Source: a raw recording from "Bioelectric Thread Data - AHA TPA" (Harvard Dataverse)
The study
The authors make bioelectric threads, which are fibrin threads (Matrigel-coated in the study's protocol) seeded with human iPSC-derived cardiomyocytes (WTC-GCaMP6f line) plus 5% human cardiac fibroblasts. The threads are meant to carry excitation between pieces of heart tissue. The collection compares fabrication conditions, including cell density, cardiomyocyte purity and maturation protocol, and also holds optical mapping recordings.

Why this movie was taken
It is one of several microscope videos of threads in culture, made with unpurified or purified cardiomyocytes at different ages. This one shows a thread seeded with unpurified cardiomyocytes, day 5 after seeding. No stimulation is recorded, and use of a contraction blocker is not stated. It is a single brightfield view converted to grey, so brightness does not report calcium or voltage. It was filmed through a microscope with a consumer camera at 29.97 frames/s: 192 frames, 33.4 ms apart, 0-6.37 s, the whole recording. The frames are shrunk from 1920x1080, with one fixed contrast and gamma 0.7. The scale is unknown and magnification differs between movies. Shifts of the whole field may be stage or camera shake. Nothing in the frames is labelled.

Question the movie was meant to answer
What does a thread seeded with unpurified cardiomyocytes look like at day 5, and does any part of it move or change shape, and if so where and with what timing?

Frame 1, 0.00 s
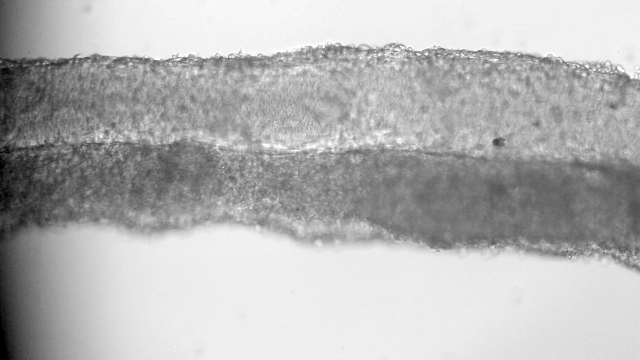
Human iPSC-derived cardiomyocytes and a small fraction of cardiac fibroblasts are growing on a fibrin thread, five days after seeding, and are meant to become a living cable that conducts excitation. In cardiac tissue generally, an action potential opens L-type calcium channels, calcium release from the sarcoplasmic reticulum drives sarcomere shortening, and gap junctions pass the excitation to neighbours. Immature iPSC cardiomyocytes often fire spontaneously, so a thread can beat without pacing. Fibroblasts and fibrin supply matrix and transmit force. Because this batch was unpurified, non-myocytes probably also occupy part of the thread and could interrupt coupling.

The construct lies as two parallel bands joined along a seam: a paler, finely granular one and a denser one that transmits less light, especially along one stretch. The denser band may carry thicker tissue or more compacted fibrin, or the two may be adjacent strands or a fold; a single brightfield plane cannot decide. Small rounded bodies stud the outer margin of the paler band, probably loosely attached or dying cells, while individual myocytes and striations are not resolved. One still cannot show beating. The test is whether regions shorten and relax relative to the rest, together or separately, since whole-field shifts would not count.

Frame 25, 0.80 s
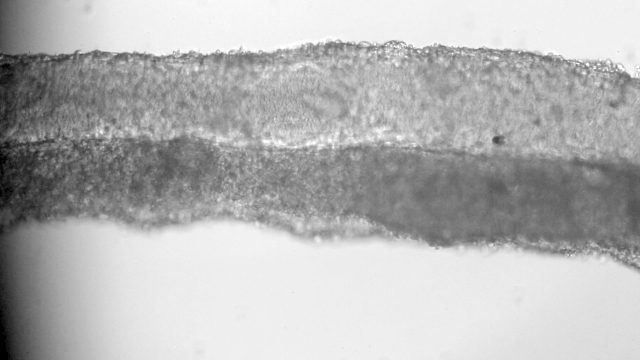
The thread is pulled sideways from about 0.65 s, possibly the start of a spontaneous beat. Until then it was not quite at rest: it crept slowly the opposite way, toward the denser band's free margin, by about 1% of its own width, as if still settling. The pull is graded. Tissue nearest the shaded edge of the view moves most, toward the paler band's free margin, the dark body about two-thirds as far and the opposite end a little over half as far. A whole-field translation would not produce this gradient, although a passive swing of the thread could.

Both bands and their seam travel together, so they are mechanically linked here. The tissue along the thread has converged by only about 0.1%, too little to locate active myocytes: synchronous sarcomere shortening in this segment, or a pull from tissue outside the view, could both bend it. The mid-length seam also loses sharpness, perhaps through tilt or a focus shift. Relaxation and a repeat would support beating; no conduction delay can be read yet.

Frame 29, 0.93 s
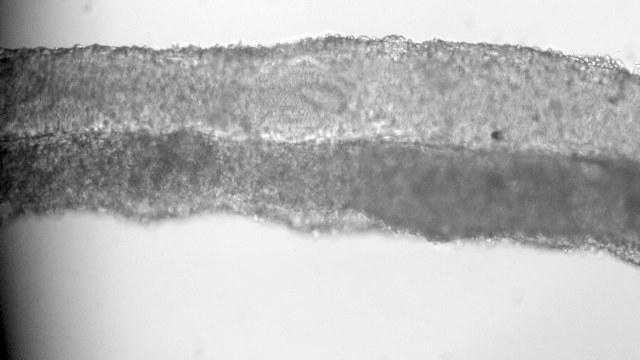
The thread is still in the pull that began near 0.65 s and has not started to relax. It keeps moving toward the paler band's free margin through to 0.93 s, giving more than a quarter of a second of movement in one direction. That is plausible for slow tension development in immature iPSC-cardiomyocytes, but equally for a passive drag.

The end nearest the shaded edge still moves most. The dark body now follows by roughly four-fifths as much and the opposite end by about two-thirds, so the gradient is flattening. Such catching up could be force transmitted through fibrin and tissue, and is not evidence of electrical conduction.

The tissue also changes shape slightly. It has converged along the thread by about 0.25%, and the denser band has narrowed by about 1%, more near the shaded edge. That is the sign expected of shortening, but tilt or roll of the thread would look similar, and the seam is blurring as if the tissue moves through focus. Recoil remains the decisive test.

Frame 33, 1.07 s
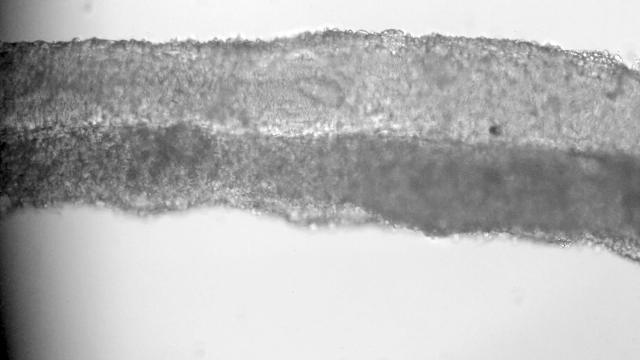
The thread is still being carried toward the paler band's free margin and has not relaxed. Tissue near the shaded edge still moves most, the dark body more than four-fifths as far and the opposite end slightly less. The advance continues through every frame, with no plateau or recoil, and has lasted about 0.4 s. That is slow for the rise of a single twitch, so a slow or sustained contraction and a passive swing both remain possible.

The thread is not rigid as it goes. Its tissue has converged lengthwise by nearly 0.4%, a little more near the shaded edge, and the denser band there has narrowed by about 3% while the paler band has not. Unequal narrowing of the two bands suggests that the thread also rolls. The lengthwise convergence could be modest sarcomere shortening, or foreshortening as the thread bows toward or away from the lens. Passive drag without deformation is therefore unlikely, but a contraction is not yet shown.

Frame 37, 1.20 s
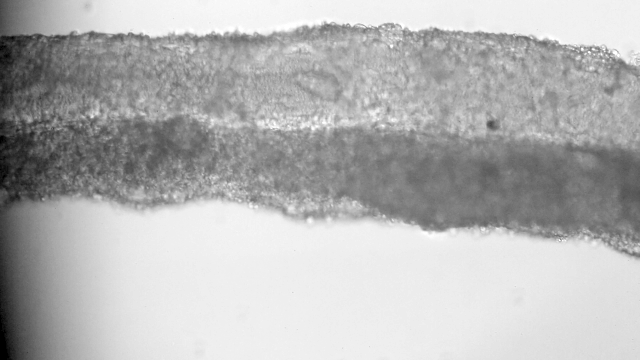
The thread is still being displaced toward the paler band's free margin, and the earlier gradient has flattened: the dark body and the far end follow the tissue near the shaded edge by about four-fifths as much or more. The advance is steady, without plateau or recoil. It has now lasted more than half a second, long for the rising phase of one iPSC-cardiomyocyte twitch, although a slow or sustained contraction is not excluded.

The whole thread also slips lengthwise toward the shaded edge, by over a third as much as it moves sideways. The far tissue slips more than the near tissue, so the segment has converged along its length by nearly 0.5%. A simple lengthwise pull from beyond the shaded edge would stretch the segment instead. Sarcomere shortening here would fit, but so would a bow or tilt in depth, and the narrowing near the shaded edge keeps growing in the denser band only, as in a roll. Faint background specks stay put, and stage movement alone could not deform the tissue. Electrical activity remains untested.

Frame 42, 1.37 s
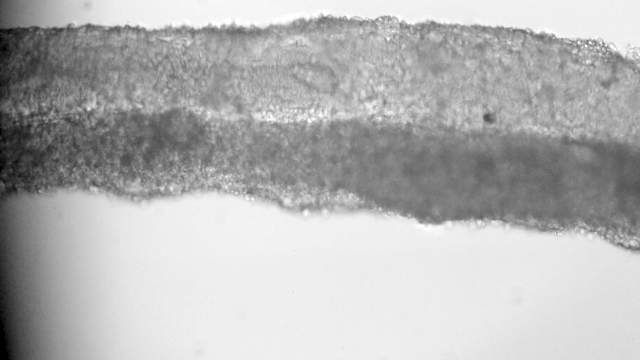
The thread is still being carried toward the paler band's free margin with no sign of relaxation, about 0.7 s after onset. The movement is closer to uniform: the dark body travels nearly nine-tenths as far as tissue near the shaded edge and the opposite end slightly less. All of it also slips toward the shaded edge, by two-fifths or more of the sideways movement. The advance is steady from frame to frame, whereas a twitch would normally slow toward a peak and then recoil.

The tissue deforms while it travels. Lengthwise convergence has reached about 0.5%, rather more near the shaded edge, and has begun to level off although the thread still moves at almost full pace. Shape change running ahead of displacement would fit tension that builds first while the slack thread catches up; a changing bow or tilt could do the same. The oval patch's outline looks crisper and the seam blurrier, so some roll or depth change is probable. Passive transport alone explains the deformation poorly, but its source is not identified.

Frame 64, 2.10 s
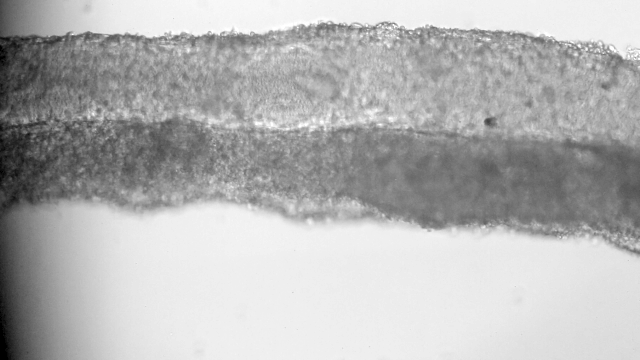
The thread stops at about 1.60 s and then recoils toward the denser band's free margin, so one-way transport is excluded. A contraction relaxing is in play, though a rocking thread would also reverse. The outward phase took a little over 0.9 s and carried the tissue near the shaded edge by about a quarter of the thread's width. The return starts at about three-quarters of the outward speed and is still under way at 2.10 s. In other iPSC-cardiomyocyte preparations, twitches usually rise faster, so if this is a beat it is unusually slow, probably sustained or filtered by slack fibrin.

Tissue near the shaded edge turns first and by 2.10 s has returned about one and a half times as far as the opposite end. The lengthwise convergence peaked near the turn at about 0.6% and is now three-quarters gone, while more than half of the displacement remains. The tissue therefore recovers its shape faster than the thread regains its place, which resembles active tension falling ahead of a sluggish passive return. The oval patch blurs while the seam sharpens, so the thread also probably rolls or changes depth. A repeat with matching timing would be a stronger test.

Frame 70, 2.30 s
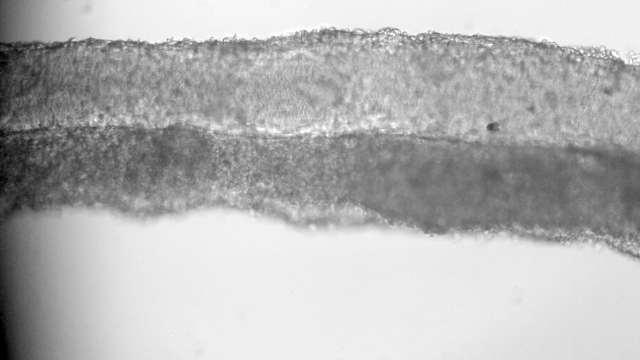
The thread is still recoiling toward the denser band's free margin, now about 0.7 s after the turn near 1.60 s, and the return is slowing: its speed has fallen to about 70% of what it was soon after the turn. Relaxing cardiac muscle slows in this way as calcium is cleared and tension decays, but elastic recoil of slack fibrin against fluid drag would too. The decay makes the cycle asymmetric, with a steady push out and a decelerating return, which suits a simple sway less well.

The gradient has largely flattened: the dark body returns about nine-tenths as far as tissue near the shaded edge and the opposite end slightly less. The thread also slips away from the shaded edge by about a third as much, reversing its earlier slip. The lengthwise convergence is almost gone, although some two-fifths of the displacement remains. What is left is therefore mostly passive return of an undeformed thread, and any sarcomere shortening in this segment would already have relaxed.

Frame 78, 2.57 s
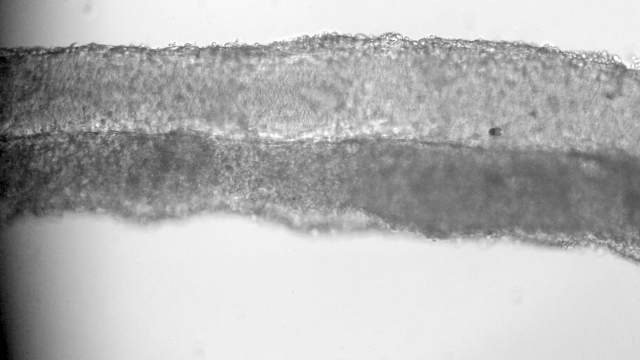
The thread is still returning toward the denser band's free margin, about 1.0 s after its turn near 1.60 s, but at less than half of its earlier return speed. The outward phase held nearly constant speed, whereas this return decays, so the two halves are not mirror images. That shape resembles a force that is applied and then withdrawn, with the thread creeping back, more than a symmetrical sway. It fits a contraction that has ended as well as the elastic recoil of any pulled thread.

The dark body and the opposite end now travel about nine-tenths as far as tissue near the shaded edge, all slipping away from that edge. The lag of the far tissue, seen on the way out as well, is probably mechanical and says nothing about conduction. The tissue has regained its resting lengthwise spacing while about a third of the displacement remains, so nothing here suggests continuing sarcomere shortening. The seam has sharpened again, probably as the thread rolls back or returns through focus.

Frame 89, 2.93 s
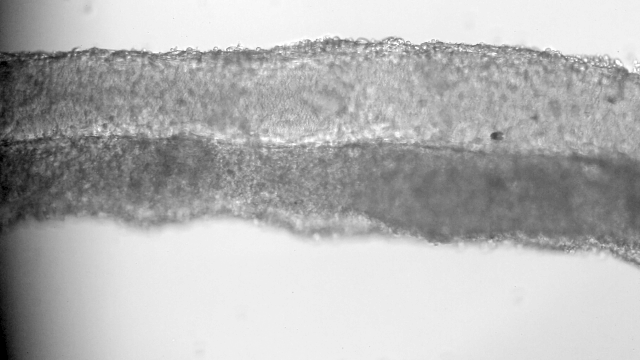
The thread is still returning toward the denser band's free margin, about 1.3 s after its turn near 1.60 s, and it keeps slowing, now to about a quarter of its early return speed. The return therefore outlasts the outward phase and follows a decaying course. Such a tail could be cardiac relaxation as calcium is cleared, but the tissue has already regained its lengthwise spacing, so slow viscoelastic creep of the fibrin, or drag from the medium, is the simpler explanation for this part.

The motion is nearly uniform: the dark body and the opposite end travel about 85% as far as tissue near the shaded edge and all slip away from that edge. With so little gradient, this stretch of movement carries little information about local force. Surface cells, seam and denser patches keep their spacing, so no further re-lengthening of the segment is detectable. Whether the cycle repeats remains the open question.

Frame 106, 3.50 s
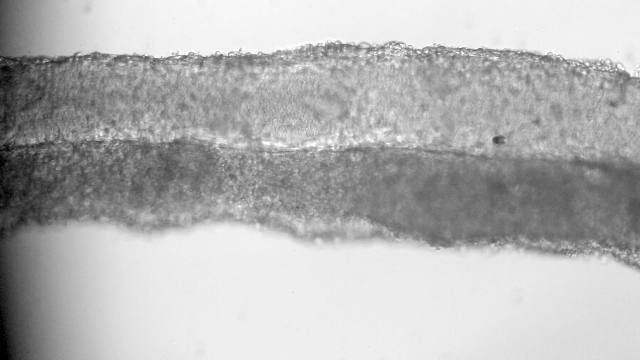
The thread is still creeping toward the denser band's free margin, about 1.9 s after its turn near 1.60 s, and has recovered some nine-tenths of its displacement. The creep has decayed to about a seventh of its early return speed without quite stopping. A steady rise and a longer, decaying fall would suit contraction followed by relaxation. So slow a tail, in tissue that is no longer deformed, more probably reflects slack fibrin recovering after load.

No second outward movement has begun in the 2.8 s since the first onset. Stem-cell-derived cardiomyocytes on other fibrin microthreads beat at about 0.84 per second at day 7 (PMC6004416), so this would be slow, though slow or irregular beating is not excluded.

Near and far tissue move almost together. Surface cells keep their resting lengthwise spacing, so no sarcomere shortening is under way here that this view can detect, while electrical activity is still untested.

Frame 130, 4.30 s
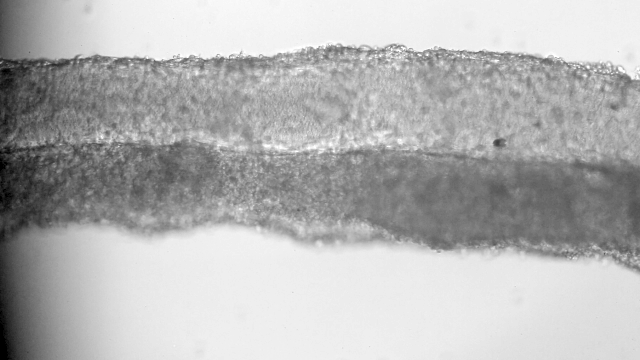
The thread is now close to rest. It creeps a little further toward the denser band's free margin, at about a tenth of its early return speed by 4.30 s, completing a smooth decay that began soon after the turn near 1.60 s. A decaying tail is compatible with cardiac relaxation, but stretching over more than two seconds, and long after the tissue regained its spacing, it fits better the slow recovery of slack, viscoelastic fibrin in the medium.

Tissue near the shaded edge, the dark body and the opposite end shift by similar small amounts, and the thread has come back to within a few hundredths of its excursion from where the pull began. Lengthwise spacing is the same as before the pull, so the deformation was fully reversible, as a contraction would be and as an elastic bend would be. No second outward movement has begun about 3.6 s after the first, so rhythmic beating is not shown, though slow beating or electrical activity without visible contraction remains possible.

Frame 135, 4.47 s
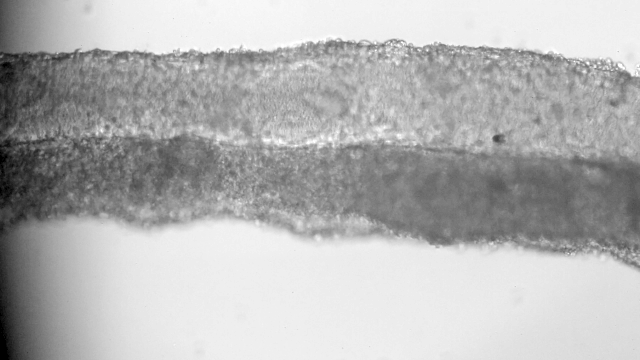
A second outward pull has begun, closely resembling the first, so the thread is probably being driven by a recurring force, with slow spontaneous beating the leading candidate. From near rest, it starts moving at about 4.32 s toward the paler band's free margin, roughly 3.7 s after the first onset. Damped fibrin would not relaunch itself after settling, so new force must have arrived, though outside rocking or fluid motion could also recur. The creep just before this onset matches the creep at the start of the recording, which was therefore probably the tail of an earlier, unseen pull.

The gradient repeats too: tissue near the shaded edge moves most, the dark body about two-thirds as far and the opposite end a little over half, unlike uniform stage translation. Lengthwise convergence returns with the pull, about 0.1% so far, as in the first. Two onsets give one interval, about 16 per minute if regular. Fibrin-based tissues of human stem-cell cardiomyocytes can fire this slowly (0.08-0.7 Hz, PMC3197640), but this is not yet a demonstrated rhythm or evidence of conduction.

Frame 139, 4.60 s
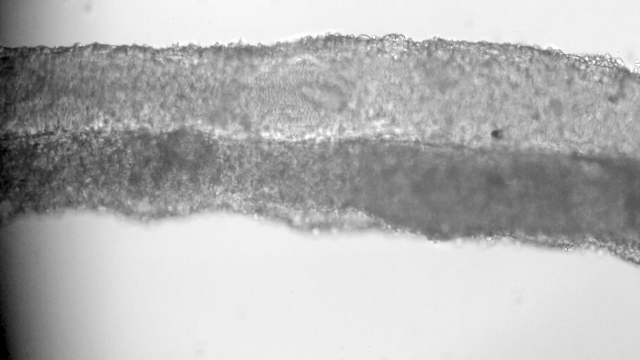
The second pull is still building and follows the course of the first, which strengthens the case for a recurring force, possibly slow spontaneous beating. Nearly 0.3 s after its onset, the thread is still advancing toward the paler band's free margin, without plateau or recoil. Tissue near the shaded edge leads, the dark body covers roughly three-quarters of that distance and the opposite end about two-thirds, with some slip toward the shaded edge. The first pull looked the same at 0.93 s.

The shape change repeats as well: the tissue has again converged lengthwise by about 0.25%, and the denser band has narrowed by over 1%. The seam blurs, so the tissue probably rolls or changes depth again, and part of the convergence may be tilt. Myocytes shortening in this segment, or a bend imposed from outside it, could both give this pattern. A turn about 0.9 s after onset, near 5.2-5.3 s, would make the match closer without identifying the source.

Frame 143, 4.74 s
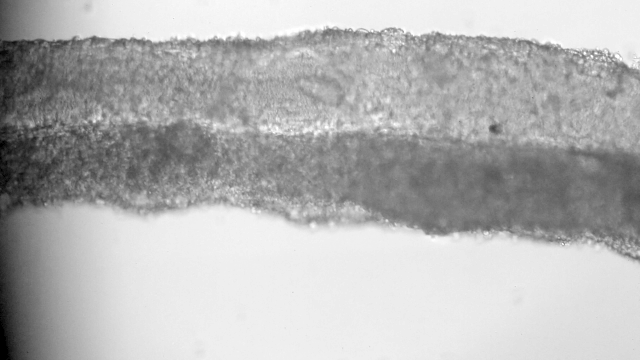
The second pull continues along the course of the first, with the far part of the thread again catching up with the part near the shaded edge. About 0.4 s after onset, tissue there still leads, while the dark body covers roughly four-fifths of its distance and the opposite end slightly less, the pattern seen at 1.07 s. The advance is steady, without plateau or recoil.

Such repetition would suit a discrete spontaneous contraction, because each cardiac calcium release tends to produce a similar shortening. The same outside pull acting on the same slack fibrin would also repeat its lag.

The tissue has converged lengthwise by nearly 0.4%, the same as at this stage of the first pull, and the denser band again narrows near the shaded edge while the paler one does not. The lengthwise part may be modest shortening of the segment or foreshortening by a bow in depth; the unequal narrowing points to a roll. The turn is still the missing part of the match.

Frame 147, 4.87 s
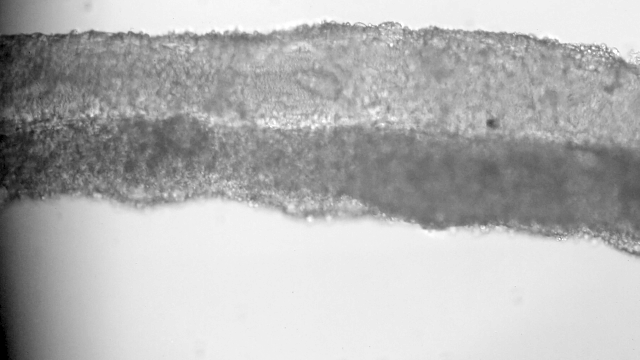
The second pull is still carrying the thread toward the paler band's free margin, a little over half a second after onset, and the gradient has again flattened. The dark body covers nearly nine-tenths of the distance moved near the shaded edge and the opposite end about four-fifths, with a lengthwise slip toward the shaded edge over a third as large, much as at 1.20 s. The advance is even from frame to frame, with no turn yet.

The construct thus responds reproducibly: tissue near the shaded edge swings first, then the rest is carried along. The slip is again slightly larger at the far end than near the shaded edge, so the segment has converged by about 0.45%. A plain lengthwise pull from beyond that edge would stretch it, so either the myocytes here shorten a little or the thread bows in depth as it bends. The oval patch sharpens and the seam blurs, which supports some roll or depth change. The source of the force, myocytes or outside motion, stays open.

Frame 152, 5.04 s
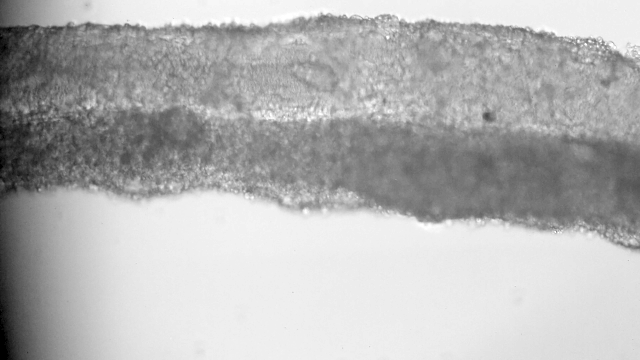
The thread is still being pulled about 0.7 s after the second onset, matching the first pull at 1.37 s in both pattern and phase. It advances toward the paler band's free margin at an even pace. The dark body moves nearly nine-tenths as far as tissue near the shaded edge, the opposite end slightly less, and all slip toward the shaded edge by almost half as much.

This even speed is not what one twitch of local myocytes would normally give, since shortening slows as force nears its peak. The tissue's own deformation does slow, however: lengthwise convergence has reached about 0.5% and is levelling off while the thread still travels. Tension that builds early, with the slack thread following, would produce both; a changing bow or tilt is the alternative. The close match shows that the driving motion repeats, but not that it is cardiac.

The oval patch's outline is crisper, as in the first pull, probably from the same tilt or depth change. No turn has come yet.

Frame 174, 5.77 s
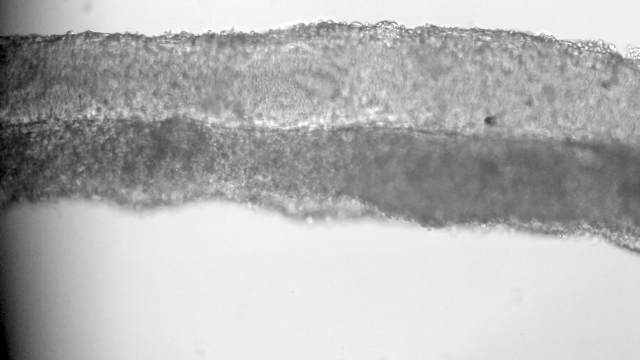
The second pull peaks and reverses at about 5.27 s, a little over 0.9 s after onset, as in the first. This makes one recurring cycle more credible, with slow spontaneous contraction still a leading candidate. The thread slows over the last tenth of a second before the turn, then swings back toward the denser band's free margin.

Tissue near the shaded edge again returns most, the dark body about three-quarters as far and the opposite end about two-thirds. That gradient argues against simple stage translation and fits a bend that is strongest near that edge, whether made by myocytes or imposed from outside.

Lengthwise convergence again peaked near the turn at about 0.6%, and about three-quarters of it has gone by 5.77 s while more than half of the displacement remains. A thread merely carried back and forth along one path would not separate shape from position like this; tension falling ahead of a sluggish recoil would. The seam sharpens while the oval patch blurs, as in the first return, so a roll or depth change still contributes, and sarcomere re-lengthening cannot be isolated. Neither the source of force nor conduction is shown.

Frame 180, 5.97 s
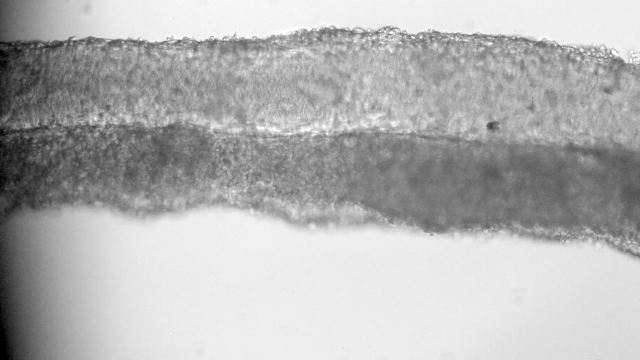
The thread is still recoiling from its second pull, about 0.7 s after the turn near 5.27 s, and it is slowing as it did at the same stage of the first return, to about two-thirds of its early return speed. That repeat makes a reproducible, decaying recovery convincing. Decay is what relaxing muscle shows, but fibrin recoiling against fluid drag would give it as well.

The swing toward the denser band's free margin is already nearly uniform. The dark body moves about nine-tenths as far as tissue near the shaded edge and the opposite end almost as much, the same as at 2.30 s, and all slip away from that edge by over a third as much.

Lengthwise convergence is nearly gone although some two-fifths of the displacement remains, again as in the first cycle. Any sarcomere shortening in this segment would therefore have relaxed, leaving a passive return.

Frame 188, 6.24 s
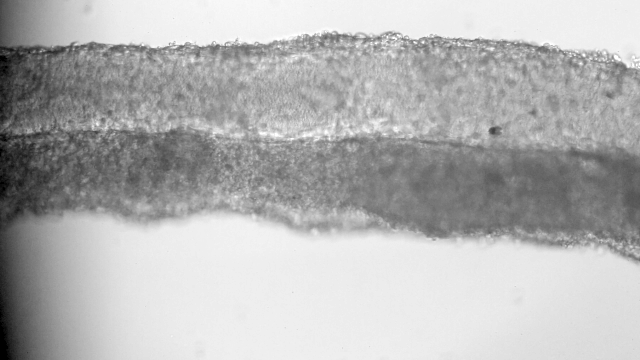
The thread is still recovering from its second pull, about 1.0 s after the turn near 5.27 s, and keeps slowing, to roughly half of its early return speed. The dark body and the opposite end travel nearly nine-tenths as far as tissue near the shaded edge, all slipping away from that edge, much as at 2.57 s. Such uniform motion says little about where force arises.

The two onsets and the two turns are each about 3.7 s apart, and the cycles match closely throughout. That regularity suits slow spontaneous firing by immature myocytes, and fibrin-based tissues of human stem-cell cardiomyocytes can fire at such rates (0.08-0.7 Hz, PMC3197640), but periodic outside motion would give it too. The slow outward phase, a little over 0.9 s, remains unusual for a twitch.

The tissue has regained its resting lengthwise spacing, so the brief deformation that accompanied the pull is over while the thread is still displaced. With only about 0.1 s of recording left, a third cycle cannot be tested.

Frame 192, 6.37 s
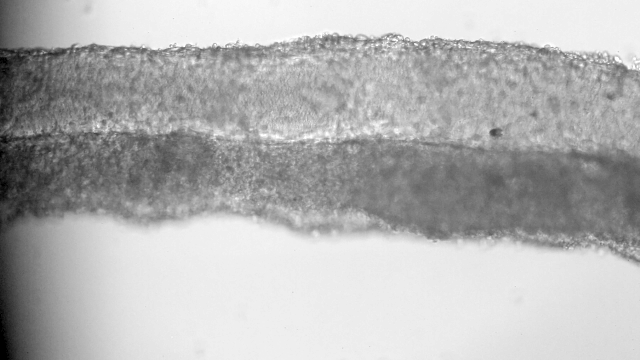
The thread is still recovering from its second pull when the recording ends, about 1.1 s after the turn near 5.27 s. It creeps on toward the denser band's free margin at under half of its early return speed, with about a quarter of the displacement left, and near and far tissue move almost equally. The first return was equally unfinished at this stage, so the lack of rest here is expected.

Over the whole movie, this day 5 thread swings as one linked body through two nearly identical cycles about 3.7 s apart, each with a steady outward phase of a little over 0.9 s and a longer, decaying return. In each, the tissue converges lengthwise by about 0.6% and recovers that shape well before its position. Slow spontaneous contraction is the likeliest cause, though a bow or roll could account for the convergence and periodic outside motion is not excluded. Sarcomere shortening is therefore suggested but not demonstrated, and conduction along the thread remains untested.

